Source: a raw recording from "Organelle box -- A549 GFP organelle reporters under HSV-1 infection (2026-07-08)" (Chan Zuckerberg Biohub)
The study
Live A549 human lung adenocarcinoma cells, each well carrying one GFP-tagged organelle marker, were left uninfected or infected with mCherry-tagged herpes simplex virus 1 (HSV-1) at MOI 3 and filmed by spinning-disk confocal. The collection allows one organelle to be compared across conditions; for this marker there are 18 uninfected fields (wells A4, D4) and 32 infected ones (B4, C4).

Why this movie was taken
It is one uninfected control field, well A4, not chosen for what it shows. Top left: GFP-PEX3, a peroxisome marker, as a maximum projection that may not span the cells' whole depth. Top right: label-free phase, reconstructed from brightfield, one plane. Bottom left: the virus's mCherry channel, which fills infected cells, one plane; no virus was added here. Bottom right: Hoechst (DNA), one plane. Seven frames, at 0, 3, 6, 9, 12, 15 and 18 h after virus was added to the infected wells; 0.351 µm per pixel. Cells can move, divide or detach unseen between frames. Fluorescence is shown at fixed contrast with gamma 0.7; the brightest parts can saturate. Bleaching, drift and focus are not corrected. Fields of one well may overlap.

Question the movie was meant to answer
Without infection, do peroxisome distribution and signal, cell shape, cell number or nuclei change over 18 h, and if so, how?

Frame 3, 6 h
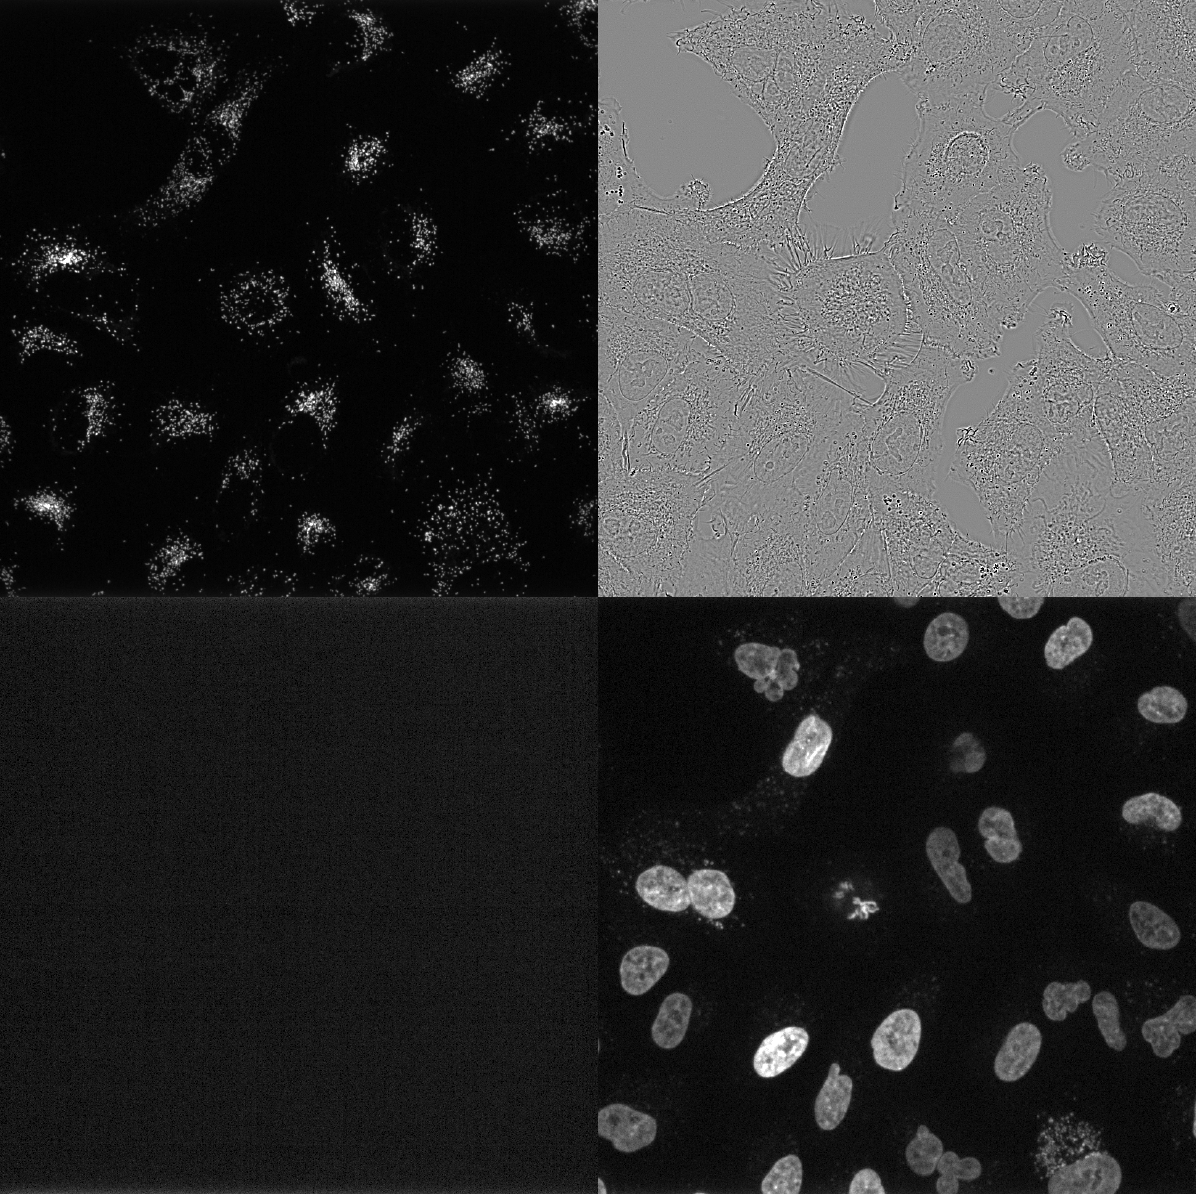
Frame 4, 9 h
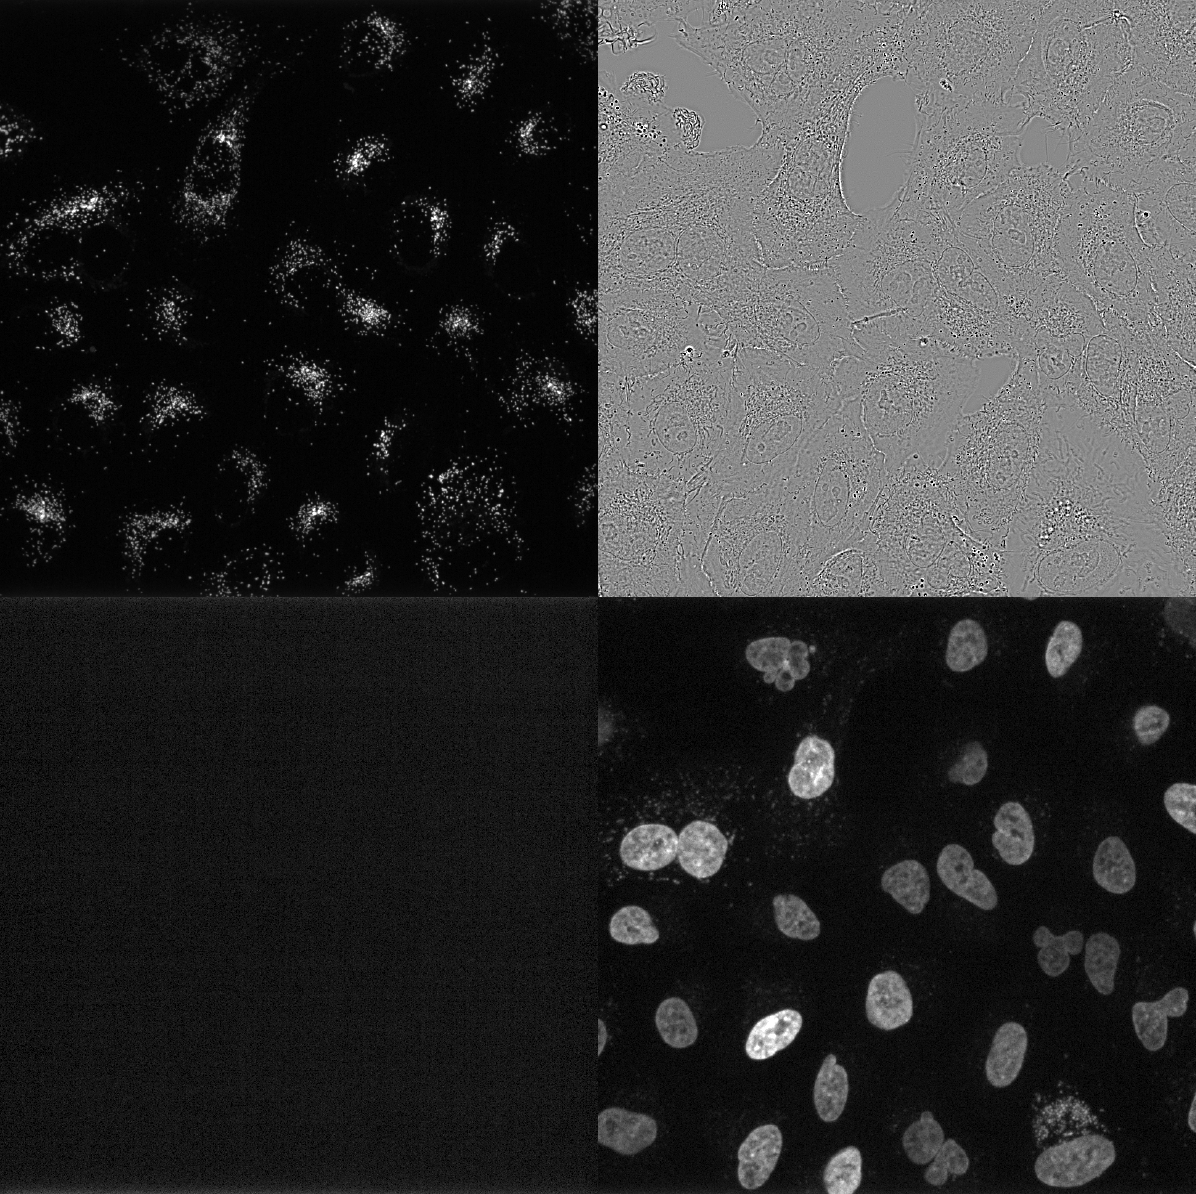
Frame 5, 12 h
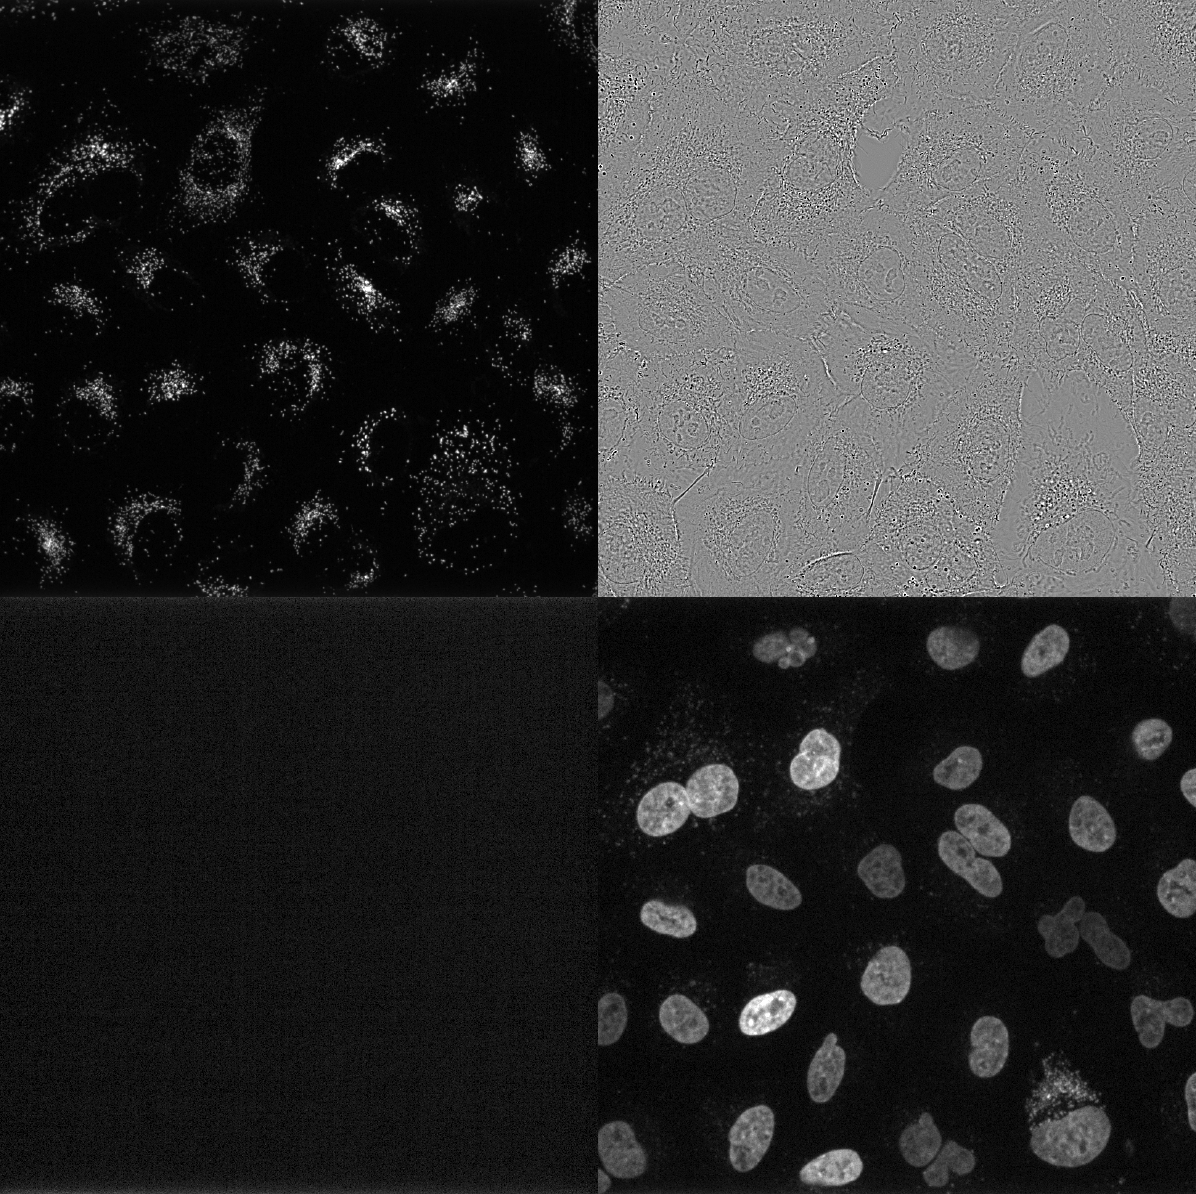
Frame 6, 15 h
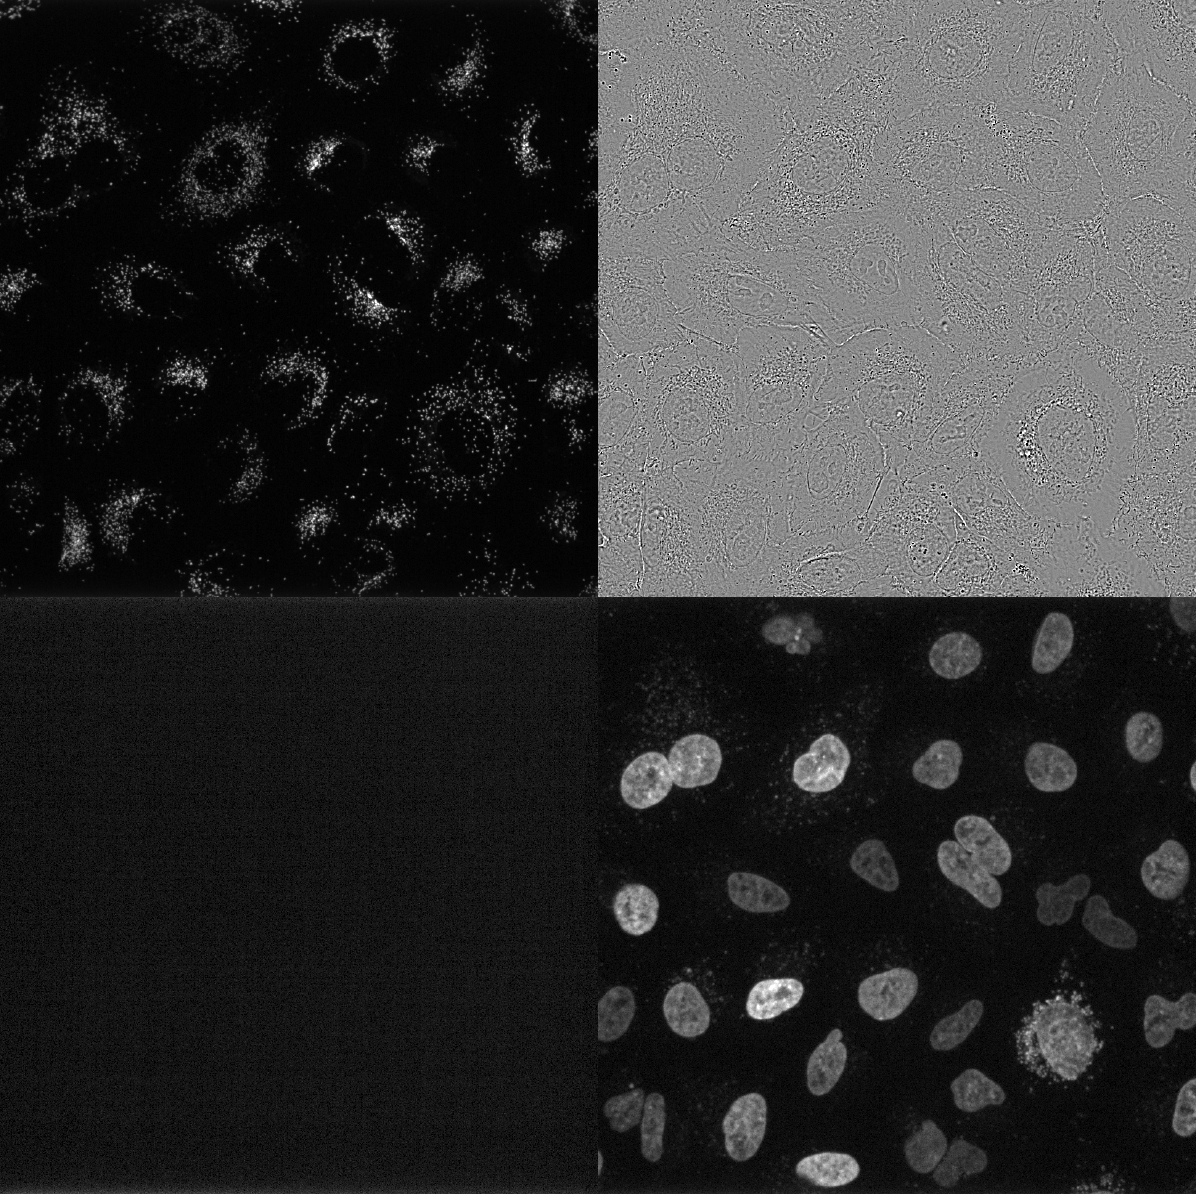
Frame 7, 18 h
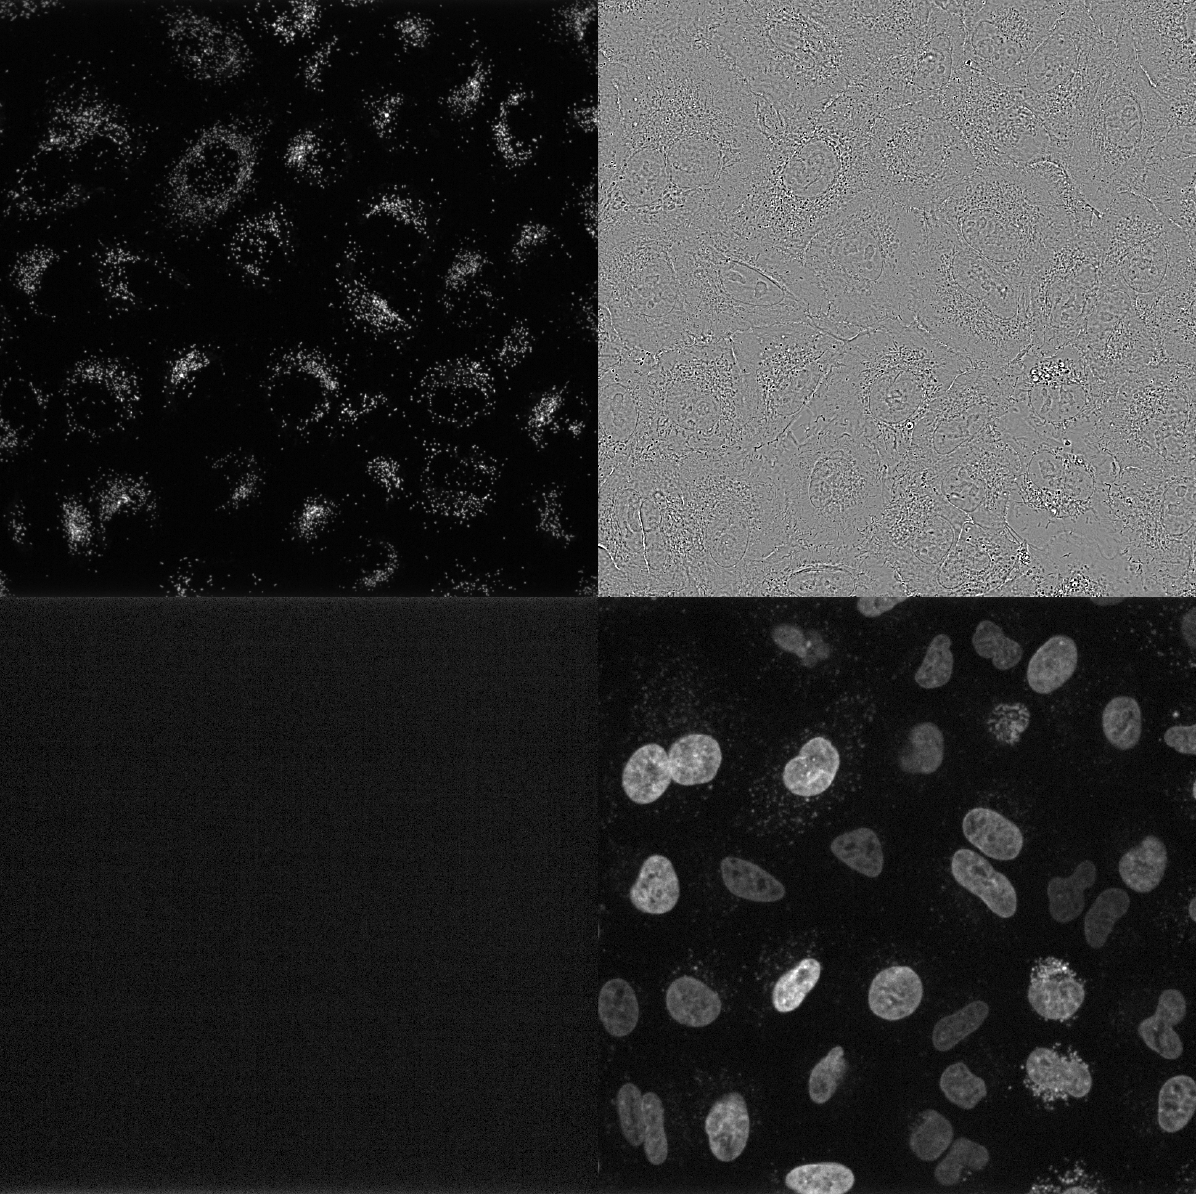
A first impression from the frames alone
A cell loaded with Hoechst-positive granules gathers them around its nucleus, then almost certainly divides and passes them to both daughters. Seen: coarse Hoechst puncta lie mostly to one side of the nucleus at 12 h and surround an enlarged, intact nucleus at 15 h. At 18 h two smaller nuclei stand in its place, each with its own halo. The PEX3 puncta follow a similar course but are different structures. Inference: an organelle load that could be mistaken for a dying or stressed state is compatible with cycling, and two organelle populations become centred around the nucleus before division. Granule identity is unknown: dye-loaded lysosomes, lipofuscin-like autofluorescence, lamellar-body-like storage or engulfed DNA are all possible.

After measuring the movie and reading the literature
One heavily granular lung cancer cell probably divides
In one case, a large uninfected lung cancer cell packed with bright dots in the DNA-dye channel is replaced within three hours by two smaller, similar nuclei that each carry about half the dots, most likely because the cell divided, although the division itself was not filmed and the dots were not identified.

First, what is missing: no mitosis or cytokinesis was filmed, no unstained or lysosome-marked control exists, and the event is one cell in one of six movies.

In this uninfected field, a large flat A549 cell at the lower right carries dozens of bright Hoechst-channel granules. It is granular from 0 h, not only from 12 h. Granules cap one side of the nucleus at 6-12 h and surround it at 15 h; angular concentration falls from 0.73-0.85 to 0.31-0.41 whatever threshold or ring width is used, and PEX3 follows more weakly. At 18 h two nuclei stand there, each with granules.

Division is the best inference, about 88%. The 433 µm² nucleus is replaced by nuclei of 258 and 263 µm². Their mean Hoechst, 235 and 246, is close to the mother's 252, while other nuclei vary with a CV of 0.49. Granule signal splits 53:47 to 56:44, and PEX3 spots 94 to 105 in the narrowest window. Another granular cell at the bottom edge is still there at 18 h, so an intruder is unlikely.

Some measurements fit less well. The daughters are 0.6, not 0.5, of the mother's area; their summed Hoechst is 1.16 times hers (1.01-1.30 after jittering the hand-drawn ellipses). Granule peaks fell from 78 to 61. The lower daughter also has granules facing its sister, and no membrane can be traced between them. Single-plane Hoechst cannot measure DNA content, and PEX3 is a projection.

The granules do not coincide with PEX3. They lie in a vesicle-rich region in phase, but not dot for dot, and at 12 h one shifted control matched better than the true alignment. Fainter puncta occur in six of six movies and the detected number rises in each, though rising background and noise may add to this. Dye-loaded or autofluorescent lysosome-like vesicles are likely, but untested.

Sharing of cargo-laden endolysosomes at division (PMC8781846) and equal inheritance of peroxisomes (PMC2633614) are known. What remains is one A549 cell whose inherited load is visible in the Hoechst channel.

The observation is confirmed. The interpretation is partly supported: this one loaded cell was very probably cycling, a small caution against reading such cells as dying. Gathering before division as a programme is not shown, because it rests on one frame during which the cell also moved about 35 µm. No second case was noticed, but the scan could not detect the known daughters, so rarity is not established.

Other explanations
1. A second granular cell moved in (about 6%). For: another granular cell is at the bottom edge at 15 h, and the tracked cell itself moved about 35 µm in 3 h. Against: a granular cell is still at that edge at 18 h, and the 433 µm² nucleus must vanish while two matched smaller ones appear. 
2. Nuclear division without completed cytokinesis (about 20%; counted within division). For: no membrane traced. Against: nuclei about 26 µm apart with separate granule and PEX3 territories, unlike the touching pair at upper left. 
3. Nuclear fragmentation of a dying cell (<3%): nuclei are smooth, similar and on flat attached cytoplasm. 
4. For the granules: lipofuscin or lamellar-body autofluorescence (about 25%, part of the 75% above), engulfed DNA (about 10%), microbes (<5%; dots lie in the perinuclear vesicle region). None can be separated without an unstained control. 
5. The 15 h ring reflects migration, shape change or nuclear repositioning, not preparation for division (about 50%). 
6. The field-wide rise in puncta is partly focus, background or noise: background (16 to 21) and filtered-image noise (2.7 to 3.7) also rose in the main movie, so the fixed threshold became more permissive; size of this effect not measured.

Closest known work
Nearest: PMC8781846 (opened): particle-laden endolysosomes, perinuclear in interphase, cluster in anaphase and telophase in HeLa cells, with inheritance by daughters discussed; A549 also used. Same: visible vesicle cargo shared at division. Different: nanoparticle cargo, mitosis imaged directly. Left as new: only one uninfected A549 cell whose cargo is seen in the Hoechst channel. 
PMC2633614 (opened): peroxisomes cluster at spindle poles and are inherited in equal numbers in HEK293, HeLa and NIH3T3. Same: near-equal peroxisome sharing. Different: mitosis filmed, no Hoechst granules. 
PMC8836802 (opened): lysosomes in human neural stem cells asymmetric (at least 1.5-fold) in about 27-40% of divisions. This pair, 1.14- to 1.27-fold, is below that threshold, though measured differently. 
PMC11623935 (opened): fluorescent weak bases are captured by lysosomes; Hoechst not found in the passages returned. 
PMC11468280 (opened by word search): long live imaging with Hoechst; no lysosomal puncta found in the returned passage. 
PMC6199859 (opened by word search): flat giant A549 cells made with staurosporine divide again after removal. Different: drug-induced, no granules in passages read. 
PMC6392149 (not opened): Hoechst photoconversion.

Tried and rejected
Automatic watershed merged granules with the nucleus (613 µm² at 15 h), so hand ellipses were used and jittered. The all-frame load scan found other loaded cells but missed the known daughters, so its negative was discarded. Dot-to-dot match with phase: none. Match with PEX3: none. A granular binucleate cell in D4_4 did not divide; it drifted out of the focal plane. Searches for published Hoechst accumulation in lysosomes returned only related weak bases. I earlier described the granules as lying away from the sister in both daughters; that is narrowed to the upper one.

